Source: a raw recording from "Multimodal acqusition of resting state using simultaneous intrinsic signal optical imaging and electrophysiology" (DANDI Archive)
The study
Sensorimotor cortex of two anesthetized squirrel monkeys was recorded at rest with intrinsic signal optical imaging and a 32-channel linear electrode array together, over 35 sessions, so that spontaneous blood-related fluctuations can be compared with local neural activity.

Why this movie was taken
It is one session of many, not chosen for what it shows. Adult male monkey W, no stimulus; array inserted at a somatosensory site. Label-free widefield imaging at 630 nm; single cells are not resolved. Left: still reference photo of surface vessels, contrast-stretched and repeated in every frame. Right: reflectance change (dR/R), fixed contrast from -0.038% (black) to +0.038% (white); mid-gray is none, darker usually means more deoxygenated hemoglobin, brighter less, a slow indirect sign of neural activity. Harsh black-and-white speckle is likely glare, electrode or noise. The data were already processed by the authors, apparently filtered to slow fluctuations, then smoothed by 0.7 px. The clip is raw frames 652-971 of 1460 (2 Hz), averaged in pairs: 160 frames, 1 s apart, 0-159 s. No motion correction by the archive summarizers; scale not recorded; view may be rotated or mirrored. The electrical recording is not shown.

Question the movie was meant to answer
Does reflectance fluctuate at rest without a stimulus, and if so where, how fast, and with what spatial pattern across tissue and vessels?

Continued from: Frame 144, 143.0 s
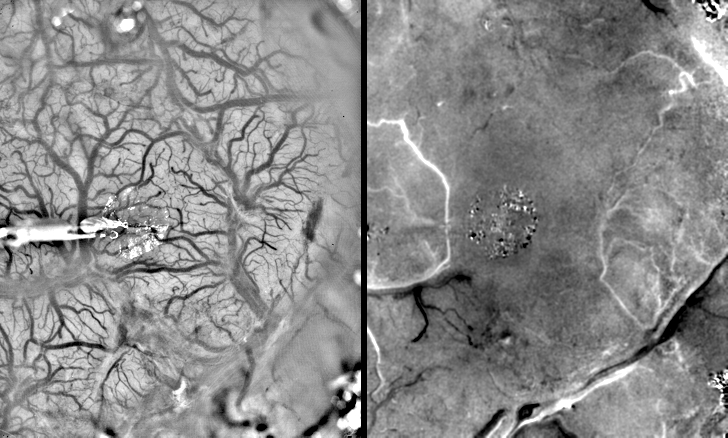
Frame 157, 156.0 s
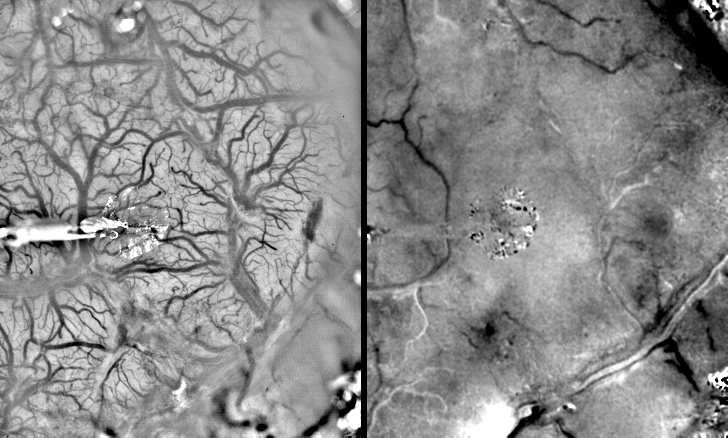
The cortex around the central vein goes through another short oxygen deficit while fresher blood enters the vein. Dark patches form on both sides of its upper tributary by 147 s and mostly clear by 154 s, leaving a compact core at 156 s. The tributary, faintly dark at 145-148 s, brightens through 150-153 s although the patches beside it are dark, so its blood probably comes from farther out. In the trunk, a pale lane runs beside a dark one; a dark branch draining tissue inside the bend joins on the dark side, so two streams can explain the paired lines, although slight movement may contribute.

Behind the array, the vessel fades, darkens upstream by 154 s and is black to near the large vein by 156 s, while the small branch below goes from black to bright. Uppermost tissue is darkest near 150-154 s, before a vessel crossing it blackens at 156 s, which could reflect delayed drainage. Tissue between array and central vein pales, so territories remain out of step.

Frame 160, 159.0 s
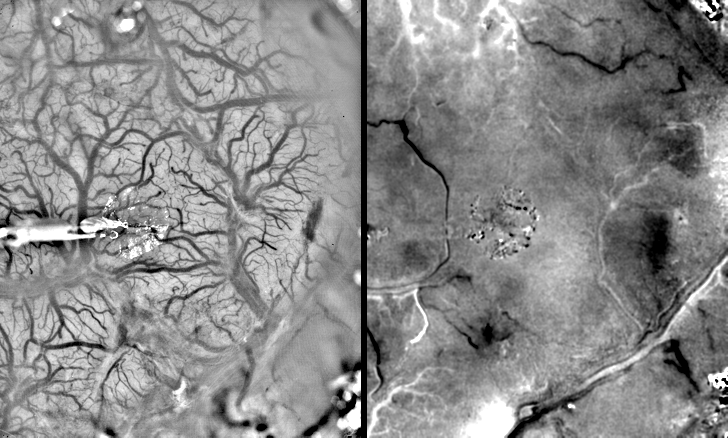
The cortex beyond the central vein deepens its oxygen deficit while the vein beside it stays slightly pale. The compact core grows from a small spot at 156 s into a black, elongated patch at 159 s, and a second, sharply bounded deficit forms farther up, edged by a brightening vessel. Inflow has probably fallen behind oxygen use in both. The upper tributary fades to near neutral and stands out mainly because its surroundings darken, while the trunk toward the oblique band brightens a little and loses its dark companion line. That blood therefore probably comes from other catchments.

The uppermost vessels and nearby tissue brighten fastest, probably a local inflow surge, while a winding vessel at the far upper edge blackens. Behind the array, the upstream limb fades toward pale while its continuation and one lane of the trunk stay black, suggesting that the next reversal again starts upstream. The branch below the array brightens further.

The clip ends with territories still opposed: resting fluctuations here are slow, patchy and vessel-linked, with neural drive unresolved.

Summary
The anesthetized cortex continually shifts its local balance between blood supply and oxygen use. Hemoglobin reports this: at 630 nm, darkening suggests more deoxyhemoglobin or blood volume, and paling less. Beyond the central vein, tissue was dark near 12 s, pale at 21-27 and 32-38 s, dark at 41-46 s, pale at 50-54 s and dark at 61-66 s. It kept reversing, ending with a dark core at 159 s.

The sharpest lines are probably veins. The signal lies inside the dark reference tributaries and, after a junction, keeps to separate lanes of the trunk: behind the array, black and pale blood from two limbs ran side by side (68 s). Such laminar streams let one vein carry several catchments, so it can oppose the tissue beside it (44, 80, 137 s). Where tissue surrounded its own small branch, the two changed together (correlation about 0.6-0.8), the vein level with the tissue or up to about 1.5 s ahead. Drainage delays of several seconds are therefore not supported as a rule. Changes in the central vein usually reached the upper tributary slightly before the trunk.

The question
Partly answered. Reflectance clearly fluctuates without a stimulus, in broad patches, compact spots and most sharply along veins. Individual reversals take about 3-10 s. Swings recur irregularly, roughly every 10-30 s. About 96% of the fluctuation power lies between 0.01 and 0.1 Hz, with almost none above, in this session and similarly in two others, so filtering largely sets the tempo. Random signals with this spectrum would recur every 15-25 s, so the central vein shows no proven rhythm. Territories are often out of step, so a uniform body-wide swing is not enough. Movement may contribute at the oblique band, and the electrode shaft's edges change with the vein behind it. The movie cannot separate neural drive from vasomotion, or oxygenation from blood volume. In rats, vasomotion near 0.1 Hz travels through surface arteries largely independently of neural activity (PMC12715225); in human cortex, slow oscillations occupy local regions with differing phase (PMC6099526).

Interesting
1. Veins carry unmixed streams (68, 85 and 140 s). In the trunk behind the array, each lane correlates up to about 0.7-0.9 with its own limb and mostly below 0.2 with the other. Each lane could therefore serve as a readout of one catchment. Confidence is high for the lanes and fairly high that these are veins. Mapping flow direction with speckle imaging or a dye bolus would test it.

2. One limb of the vein behind the array and the small branch below, both meeting the large vein, are opposed through most of the clip (correlation about -0.7, unlikely by chance), and so is their surrounding tissue (about -0.55). The strip beside the oblique band similarly opposes the central vein (about -0.6). Blood might be redistributed between neighboring arterial territories, or they may be regulated separately. I am confident of the pattern, not the cause; slight movement near the array and filtering call for caution. Repeating this over all sessions, unfiltered, with arterial diameters would help.

3. Compact deficits form inside larger territories (73-78, 87-95, 156-159 s), some bordered by vessels. They could mark single arteriolar supply domains or local neural activity. Confidence is low to moderate. Registering them to an arterial map and testing local recordings for preceding activity would distinguish these.

